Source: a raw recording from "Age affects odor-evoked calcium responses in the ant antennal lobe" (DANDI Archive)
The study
The authors image odour-evoked calcium in the antennal lobe of living clonal raider ants (Ooceraea biroi) and ask whether odour coding differs between young, nurse-like ants (about two weeks old) and older, forager-like ants (about two months old). Ants received five general odorants, two alarm pheromones or paraffin oil solvent.

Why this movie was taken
It is one of many recordings, not chosen for what it shows. An 18-day-old worker (clonal line B; ie1-DsRed, ObirOrco-QF2, 15xQUAS-GCaMP6s) received 48% 4-methyl-3-heptanol, an alarm pheromone, triggered from 2.4 to 7.4 s. GCaMP6s reports calcium in Orco-positive olfactory sensory axons in glomeruli. Right antennal lobe, two-photon; up is lateral, right is anterior, though the picture may be rotated or mirrored. Top row: mean of 4 planes 25-70 µm deep; bottom: 4 planes 85-130 µm deep. Left: fluorescence, contrast fixed separately for each row. Right: dF/F against the first 3 volumes (dark grey none, brighter a rise, black -25% or lower). 40 volumes, 1.21 s apart, 0-47.18 s; 0.385 µm pixels. Only 8 of 33 planes are used. Planes are aligned in x and y only: depth shifts can cause flicker or lobe-wide mottling, and bleaching slow dimming.

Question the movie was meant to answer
Does calcium in the glomeruli change around the odour delivery, and if so where, when and for how long?

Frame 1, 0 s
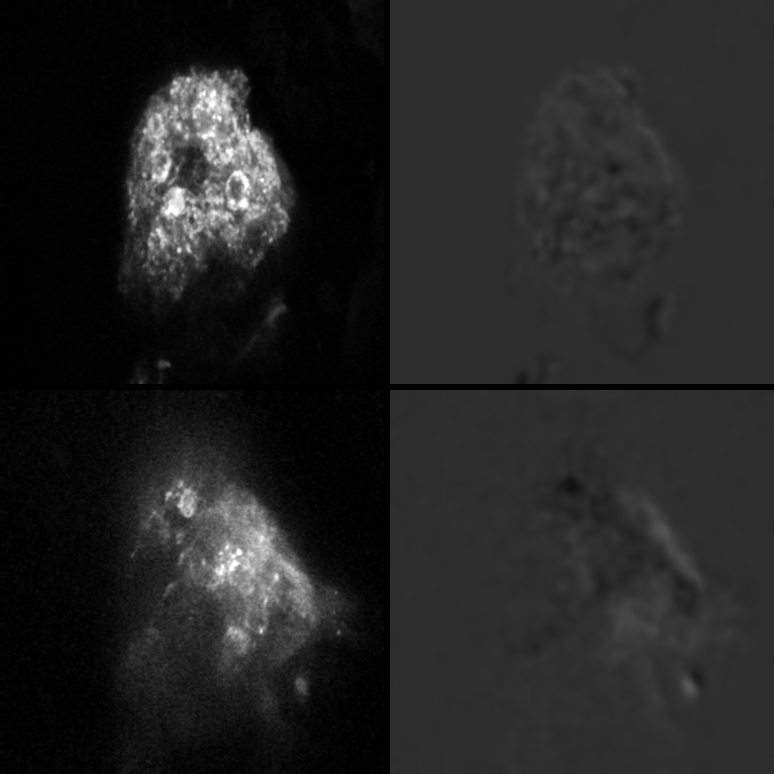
The antennal lobe is the ant's first odour-processing centre, and here we see the endings of its sensory input. Olfactory sensory neurons in the antenna detect odorants through receptors that pair a tuned odorant receptor with Orco, and each neuron sends an axon into the lobe. In insects generally, axons sharing a receptor converge on one glomerulus, where they contact projection neurons and local interneurons; clonal raider ants have roughly 500 glomeruli. When spikes arrive, calcium enters the terminals and drives transmitter release, so GCaMP6s reports presynaptic input, with a lag of a second or so and a slow decay. The experiment asks which glomeruli an alarm pheromone recruits in a young worker, and whether their calcium outlasts the pulse.

The lobe is now at rest, before the odour trigger. Resting GCaMP6s already outlines tightly packed terminals in the superficial planes, a few forming rings, probably axons arborising around a glomerulus's rim. Deeper, diffuse neuropil surrounds a few brighter clusters. That brightness mixes expression, axon density and resting calcium, so it does not by itself mean activity. No glomerulus stands out in dF/F; the faint streak along the deep lobe's anterior edge and a paired bright-dark spot fit slight tissue movement better than firing.

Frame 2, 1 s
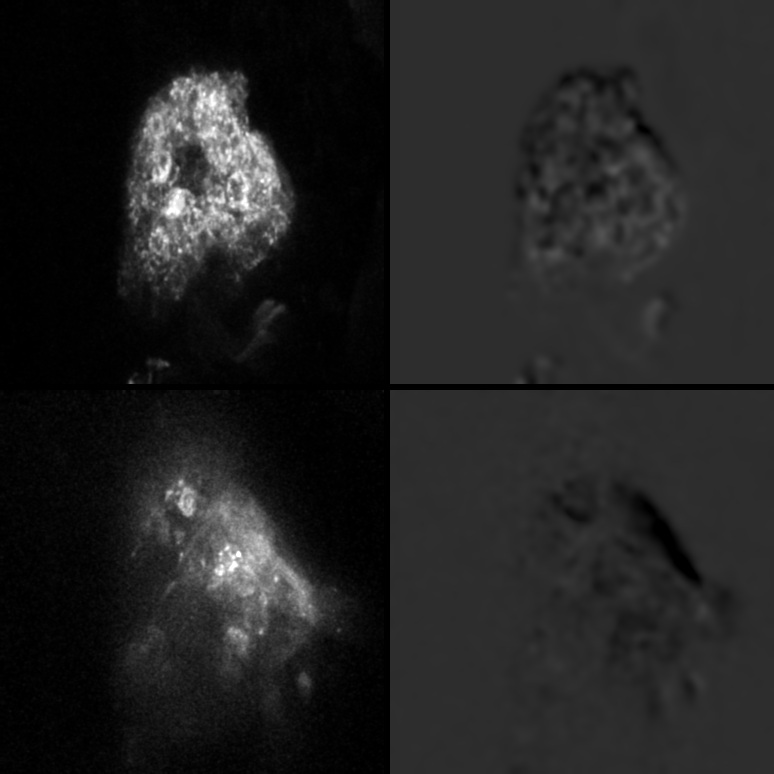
The sensory terminals still show no sign of an odour response, as expected more than a second before the trigger; the brain itself appears to have moved. Along the deep lobe's anterior margin the weak rise has flipped to a fall of about 25% or more. GCaMP6s unbinds calcium too slowly for resting axons to dim that much in one volume, and the fall follows the tissue edge instead of filling a glomerulus. At the same moment, the sharp ring of terminals in the superficial lobe blurs, a split fibre-like structure medial to the lobe comes into view, and fine mottling spreads across the superficial neuropil. Different slices of the same axons are probably now in focus. In a living ant, gut or head muscle contractions or haemolymph pumping could shift the brain this way, though none is visible here.

This supports the earlier movement reading, and sets a test: a real response should fill a whole glomerulus and persist over several volumes.

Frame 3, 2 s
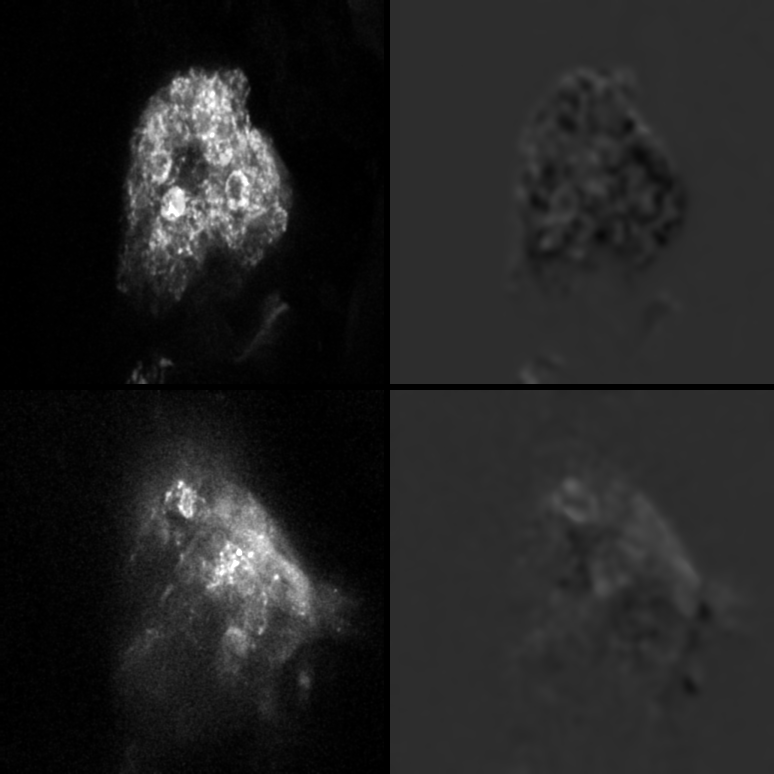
The sensory terminals have still not visibly responded, although this volume falls right at the odour trigger. Odorant must first reach the antenna, bind receptors and set off spikes, and GCaMP6s adds its own lag, so silence now says little about sensitivity to the pheromone.

The brain has instead probably moved again, partly back toward its starting position. The superficial rings of terminals are sharp once more, the split fibre-like structure medial to the lobe has narrowed to a single strand, and the deep anterior margin has regained its brightness. The faint rises at that margin and around the deep lateral cluster mirror the dips one volume earlier, and the superficial neuropil is a fine patchwork of dips, so none passes the whole-glomerulus test.

One refinement: these three volumes define the baseline, so the margin's dip at 1 s lowers its average and makes the volumes on either side look raised. The earlier "rise" there need not be a separate movement.

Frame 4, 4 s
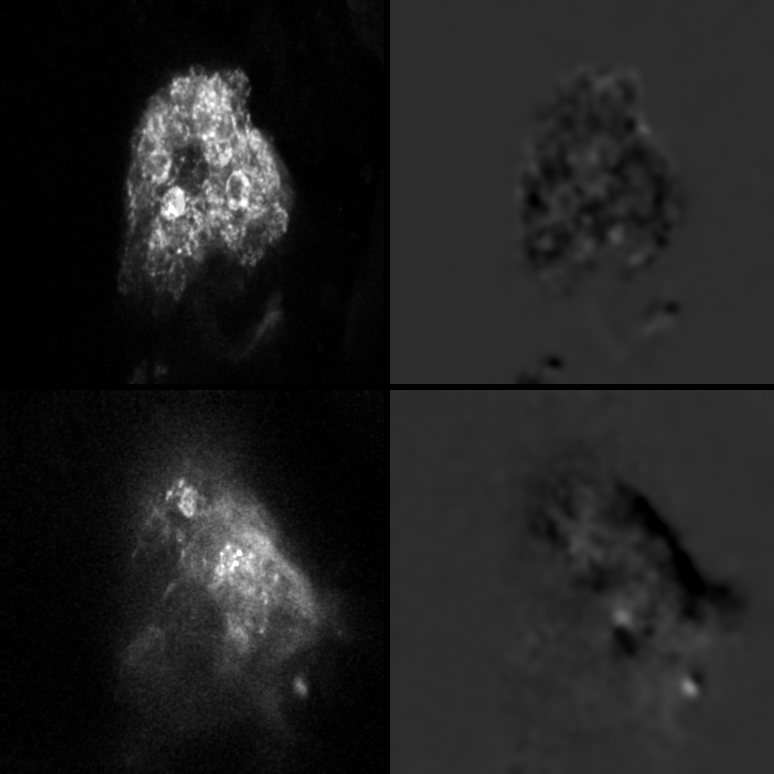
The sensory terminals have had about a second of triggered odour, yet no glomerulus has clearly responded. Valve and airflow delay, receptor activation and indicator lag could still hide early input, so this silence does not mean the ant cannot detect the alarm pheromone.

The deep brain has probably shifted again: its anterior margin falls by 25% or more along the tissue edge, as at 1 s. A rounded deep medial structure loses its outline and leaves a rise on its lateral side and a dip medially, while a small spot near the anteromedial edge appears displaced about 2 µm the opposite way. Opposing shifts suggest that the tissue deforms or tilts, bringing different axons into focus. The disturbance reaches shallower planes too: the superficial rings stay sharp, but the fibre-like structure medial to the lobe bends slightly. A startle to the odour or airflow is possible, but similar movement preceded the trigger.

Small rises near the superficial lobe's medial edge are too faint to separate from the mottling; persistence would make them candidates.

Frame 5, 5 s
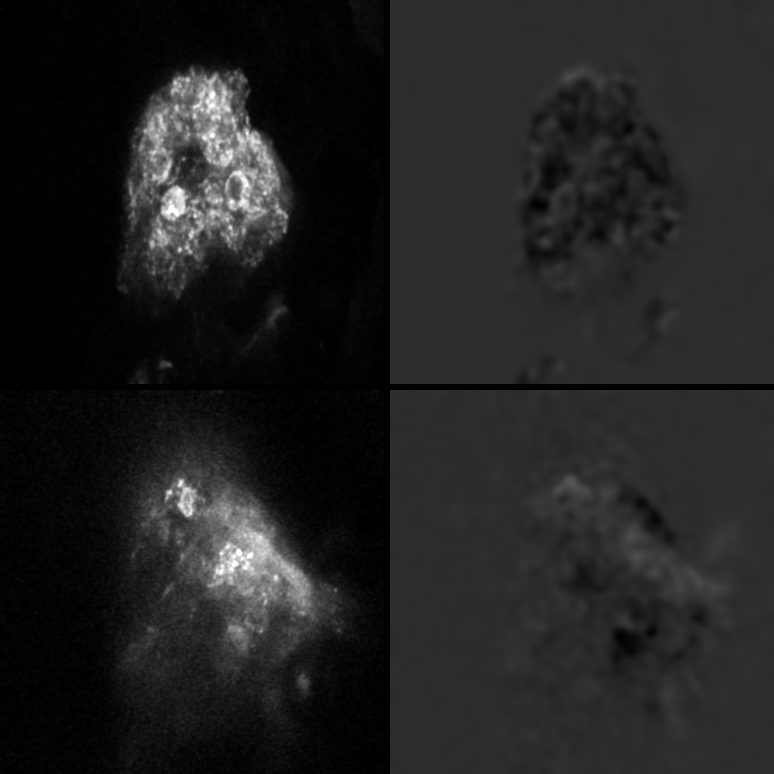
The sensory terminals still show no glomerulus-filling response about 2.4 s after the odour trigger. This silence probably reflects slow odour delivery: in two other recordings from this ant, one with this pheromone and one with ethylpyrazine, glomeruli began to brighten only about 3.6 to 6 s after the trigger. Weak input or responsive glomeruli outside these eight planes remain possible.

The deep brain seems to have partly settled back. Most of the anterior margin has regained its brightness, leaving a dip only along its lateral stretch, and the bright anteromedial spot has lost its rise. Such a fast, uneven reversal fits tissue moving through focus. The dip at the rounded medial structure remains, so that region has probably not returned to its baseline position.

The small superficial rises near the medial edge have not persisted, so they drop out as candidates. Widespread superficial dips could suggest presynaptic inhibition by local interneurons, but similar mottling preceded any plausible response. The cap over the lateral cluster is not new, since a faint outline lay there at 2 s, before odour input could register; it and a band just inside the deep anterior margin follow edges that have been moving.

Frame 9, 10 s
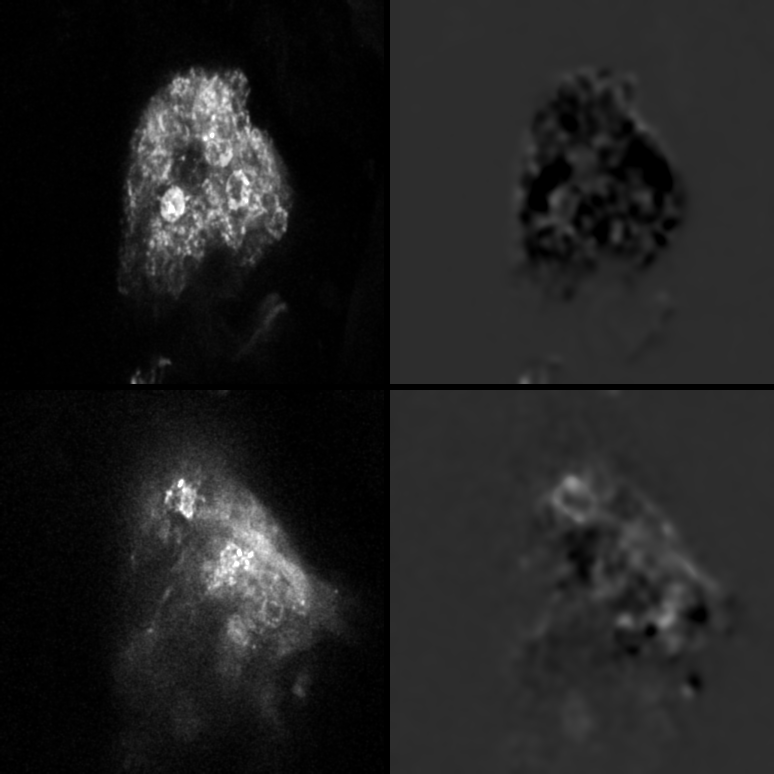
The sensory terminals now give a probable pheromone response, in a small glomerulus on the anteromedial side of the deep lobe. Its ring of terminals brightens abruptly by about 40% at 10 s, 2.3 s after the trigger ended, having stayed within about 6% of baseline through 8 s. Movement explains this poorly: the anteromedial spot shows the brain back near its 4 s position, where this site had risen only about 5%. In another recording from this ant, the same pheromone lit two neighbouring glomeruli in the matching place from about 6 to 7 s, whereas ethylpyrazine lit other glomeruli and not this site. Slow delivery may explain the late onset. The rounded structure just posterior resembles the second of that pair, but its rise sits beside dips, so its response is uncertain.

The ring around the deep lateral cluster is a weaker candidate. The cap at 5 s becomes a ring by 6 s and strengthens to 10 s, but its outline was already faintly present at 2 s and its centre barely rises, so a bright cluster sliding through focus is more likely.

In the superficial lobe, dips deepen into posterior and anterior patches, the whole losing about 14% by 10 s. A posterior terminal ring fades as another emerges anteriorly, favouring a focal shift with bleaching over presynaptic inhibition.

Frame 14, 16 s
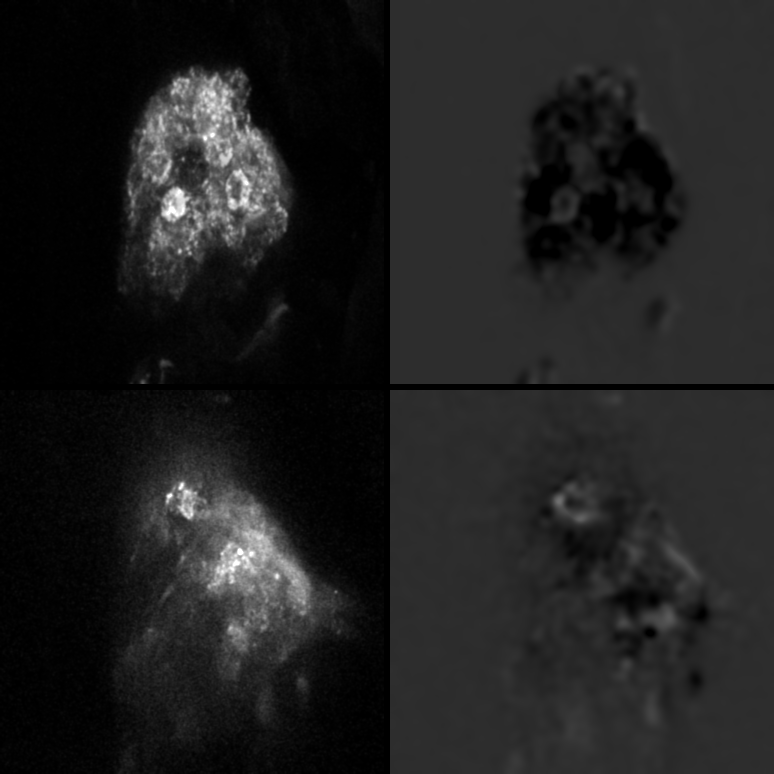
The anteromedial glomerulus stays active, strengthening the case for pheromone-driven input. Its terminals remain about 39% above baseline at 11 s, drop to about 20% at 12 and 13 s, reach about 50% at 15 s and return to about 21% at 16 s. The swings follow the rocking brain, since the rise is largest whenever the anteromedial spot is displaced as at 4 s, but the site never returns to baseline in either position. At 4 s, the same displacement raised it only about 5%. Input lasting 4 to 8 s beyond the trigger could reflect lingering odour as well as slow GCaMP6s decay.

The ring around the deep lateral cluster looks less odour-driven. It weakens at 11 s, recovers, peaks at 15 s and weakens again at 16 s along with much of the surrounding neuropil, and its centre still barely rises, so the cluster has probably been displaced.

A jolt at 13 s briefly redraws the fibre-like structure medial to the lobe, confirming that the brain is still moving. In the superficial lobe, the dips merge into broader patches by 16 s, while a posterior ring of terminals sharpens and the brightest posterior glomerulus keeps a spared rim. Such uneven loss favours continuing focal drift with bleaching, although presynaptic inhibition cannot be excluded.

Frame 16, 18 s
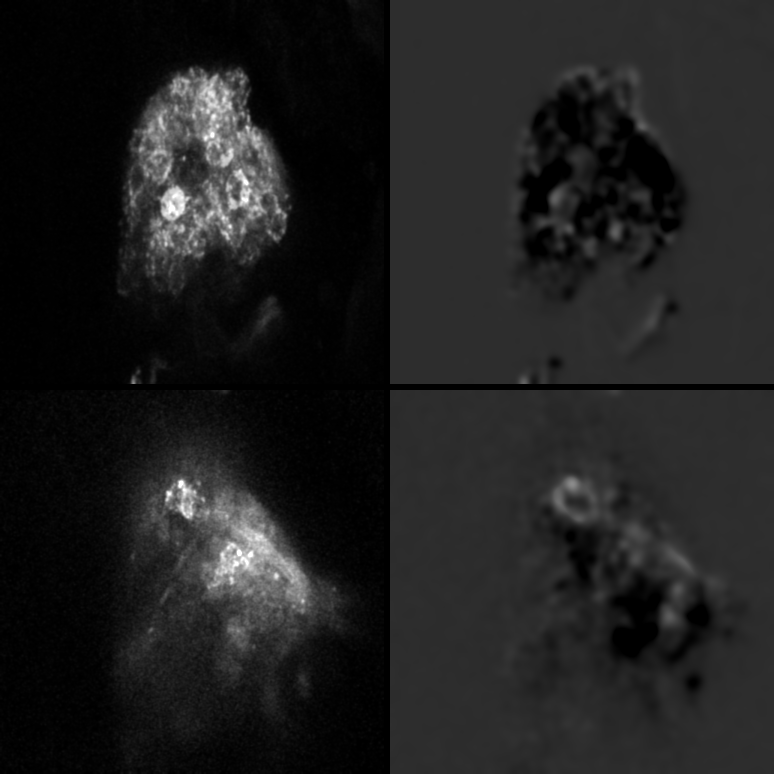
The anteromedial glomerulus holds a reduced rise of about 17 to 18%, about 10 s after the trigger ended. The anteromedial spot has left its displaced position, which probably lowers the reading, yet in similar positions up to 8 s the site lay near baseline. Its terminals therefore probably still hold raised calcium, through slow indicator decay or lingering odour. The rounded medial structure just posterior loses signal and stays dim, so neighbouring tissue is changing in the opposite direction.

The brain has also jolted again. At 17 s the fibre-like structure medial to the lobe, which should not change shape with calcium, shifts along its length, and a compact rise flares at the superficial lobe's medial edge. That spot is gone by 18 s, too brief for GCaMP6s decay after strong firing. The broad superficial dips break into finer mottling as small terminal rings sharpen, so different axons are in focus.

The brightest posterior glomerulus changes from a spared rim at 16 s to a more evenly filled patch near or slightly above baseline. One volume coinciding with movement is not a response. The ring around the deep lateral cluster strengthens and closes in the same jolt, which fits tilt or deformation better than calcium.

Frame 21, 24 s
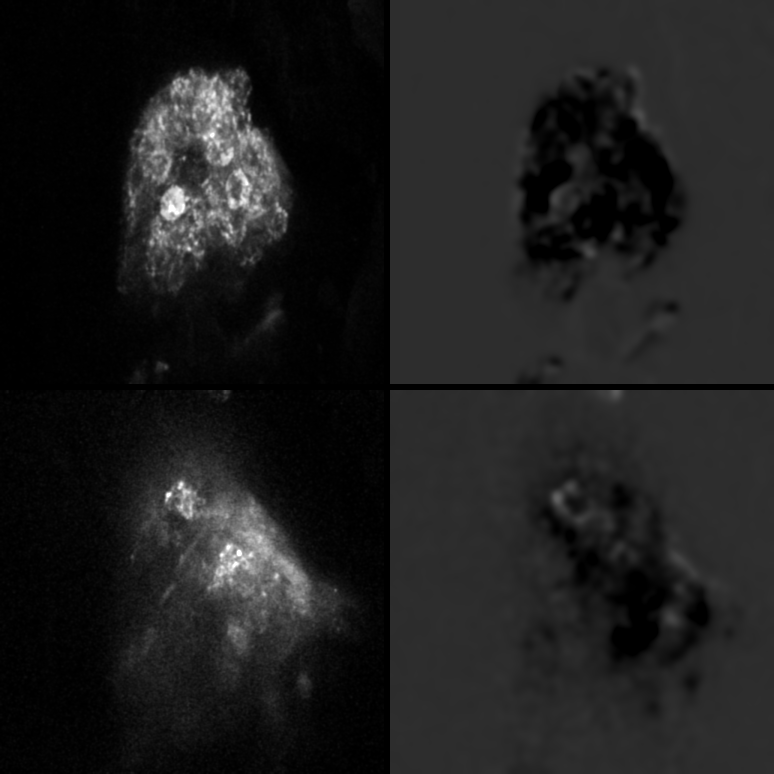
The anteromedial glomerulus's response is fading, 11 to 17 s after the trigger ended. Its rise runs at about 16 to 24% from 19 to 22 s and lifts to about 34% at 23 s, when the brain swings back to the position that showed about 50% at 15 s, then falls to about 6% at 24 s. The loss between matched positions fits calcium clearing from the terminals, while the sharp drop at 24 s also includes displacement, because much of the deep neuropil dims with it.

The brain is still rocking through focus. Within the dimmed rounded structure just posterior, a small rise appears at 21 s, vanishes at 22 s, returns at 23 s and is gone by 24 s. The fibre-like structure medial to the lobe takes a bent form at 22 s like that at 13 and 17 s, an interval of 4 to 5 s. Rhythmic pumping or muscle activity, sampled only once per volume, could produce such reversals.

The ring around the deep lateral cluster stays raised through 23 s, then weakens abruptly at 24 s with its surroundings, which fits displacement better than calcium clearing. In the superficial lobe, the brightest posterior glomerulus returns toward a spared rim as the surrounding dips merge again, so its filled patch loses strength as a candidate response.

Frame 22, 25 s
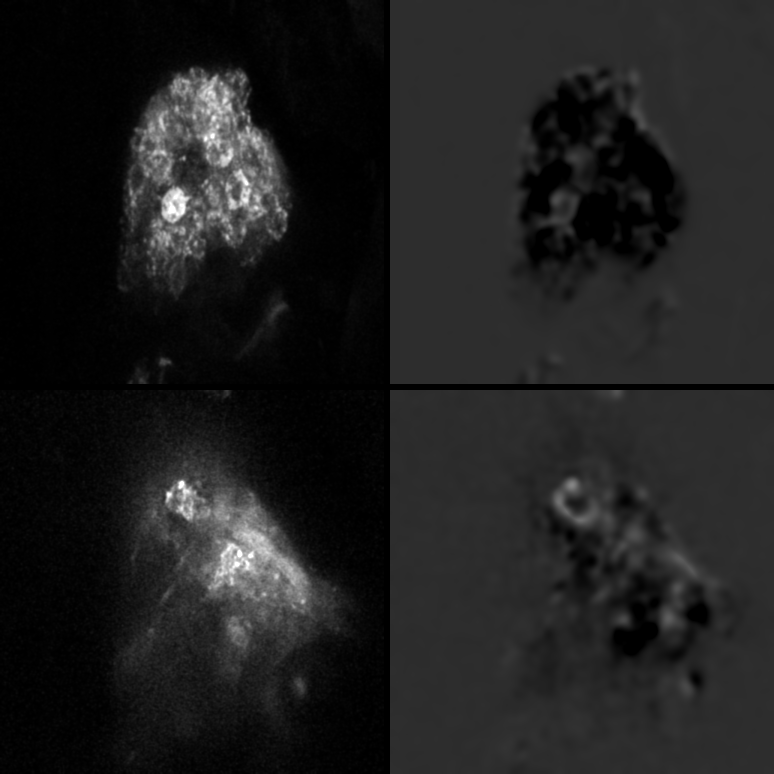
The deep brain has probably rocked back toward its position before 24 s, about 18 s after the trigger ended, and the anteromedial glomerulus regains a smaller rise. It stands about 21% above baseline, below the 34% at 23 s in a similar position, so its terminals are probably still clearing calcium and the near-disappearance at 24 s was partly displacement.

The ring around the deep lateral cluster regains strength and closes, its centre still unraised. Much of the surrounding neuropil recovers with it, a small rise reappears inside the dimmed medial structure, and the anterior margin brightens along its edge. Renewed firing could raise GCaMP6s within one volume, but it would not readily explain why the small anteromedial spot shifts at the same moment, leaving a paired rise and dip, or why the fibre-like structure medial to the lobe sharpens and lengthens.

The superficial lobe's broad dips barely change, so the lasting focal shift and any bleaching there persist. Its brightest posterior glomerulus brightens slightly around the spared rim, again alongside movement, which does not revive it as a response.

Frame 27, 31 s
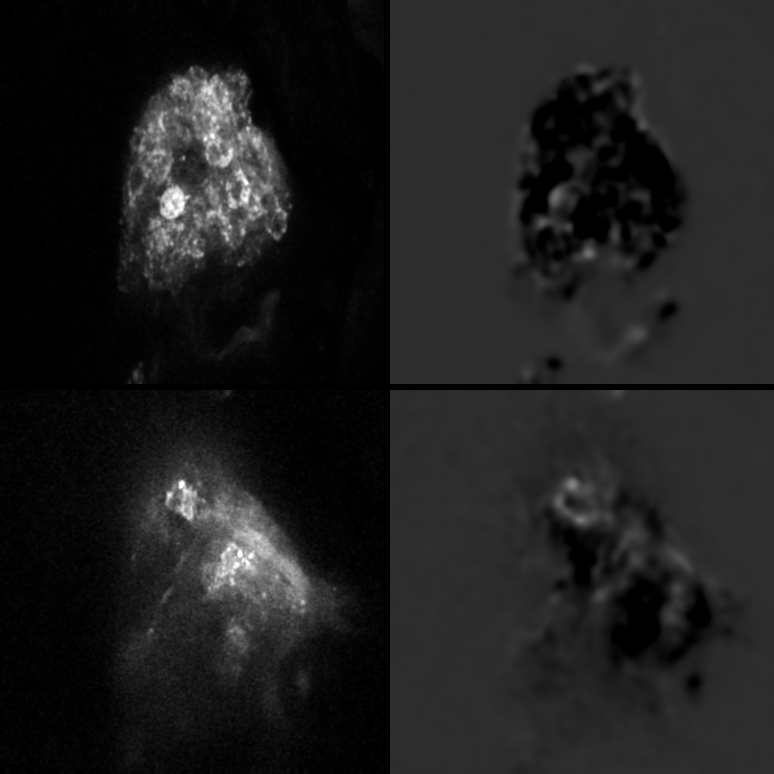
The anteromedial glomerulus is nearly back to baseline, 18 to 24 s after the trigger ended. Its largest rise now, at 29 s, is only about 13%, although the brain is then close to the position that showed 21% at 25 s; by 31 s about 4% remains. A fall over some 15 s from its peak is what clearing calcium would give, with slow depth drift as a possible contributor.

The brain is probably still rocking between a few positions. The fibre-like structure medial to the lobe bends into nearly the same displaced form at 27 and 31 s, and lies closer to its 25 s form in between. At 31 s, finer mottling, a compact rise at the superficial lobe's medial edge and a more evenly filled brightest posterior glomerulus accompany that bend, much as at 17 to 18 s. Their joint return strongly suggests that this filled patch comes from focus, not pheromone-driven input. Repeated pumping or muscle contraction could drive this, though neither is visible.

The ring around the deep lateral cluster opens and weakens at 28 s, partly recovers, fades at 30 s and strengthens again, unlike a decaying calcium transient. Just medial to it, a loss that had been growing since about 8 s remains strong, so lasting deep drift probably continues beneath the rocking.

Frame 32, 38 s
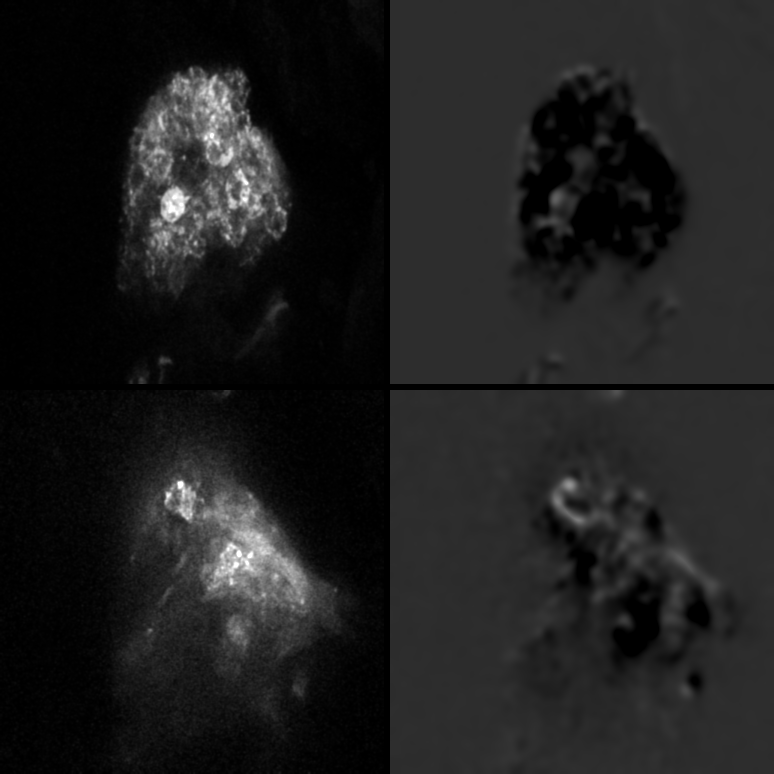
The brain is probably still moving through focus, and no new odour response emerges 24 to 30 s after the trigger ended. The small anteromedial spot regains its paired rise and dip at 33 and 38 s, marking the position in which the anteromedial glomerulus had been brightest. That glomerulus now rises only about 6 to 8%, much as at 4 s, so its response has probably ended.

A curved rise along the medial side of the central deep cluster appears at 34 s, fades at 35 s, returns more strongly at 36 s as a partial ring, and is gone by 38 s. GCaMP6s could rise this quickly, but strong firing should leave a tail, as the anteromedial glomerulus did; here the rise vanishes within one volume, while neuropil medial to the cluster flares and fades with it. Bright axon clusters shifting in depth could therefore produce such rims without calcium entry, which further weakens the case for the lateral cluster's ring. That ring fluctuates too, and is strong but open anteriorly at 38 s.

In the superficial lobe, dips merge again and the brightest posterior glomerulus becomes less evenly filled, repeating the earlier reversal rather than showing late inhibition.

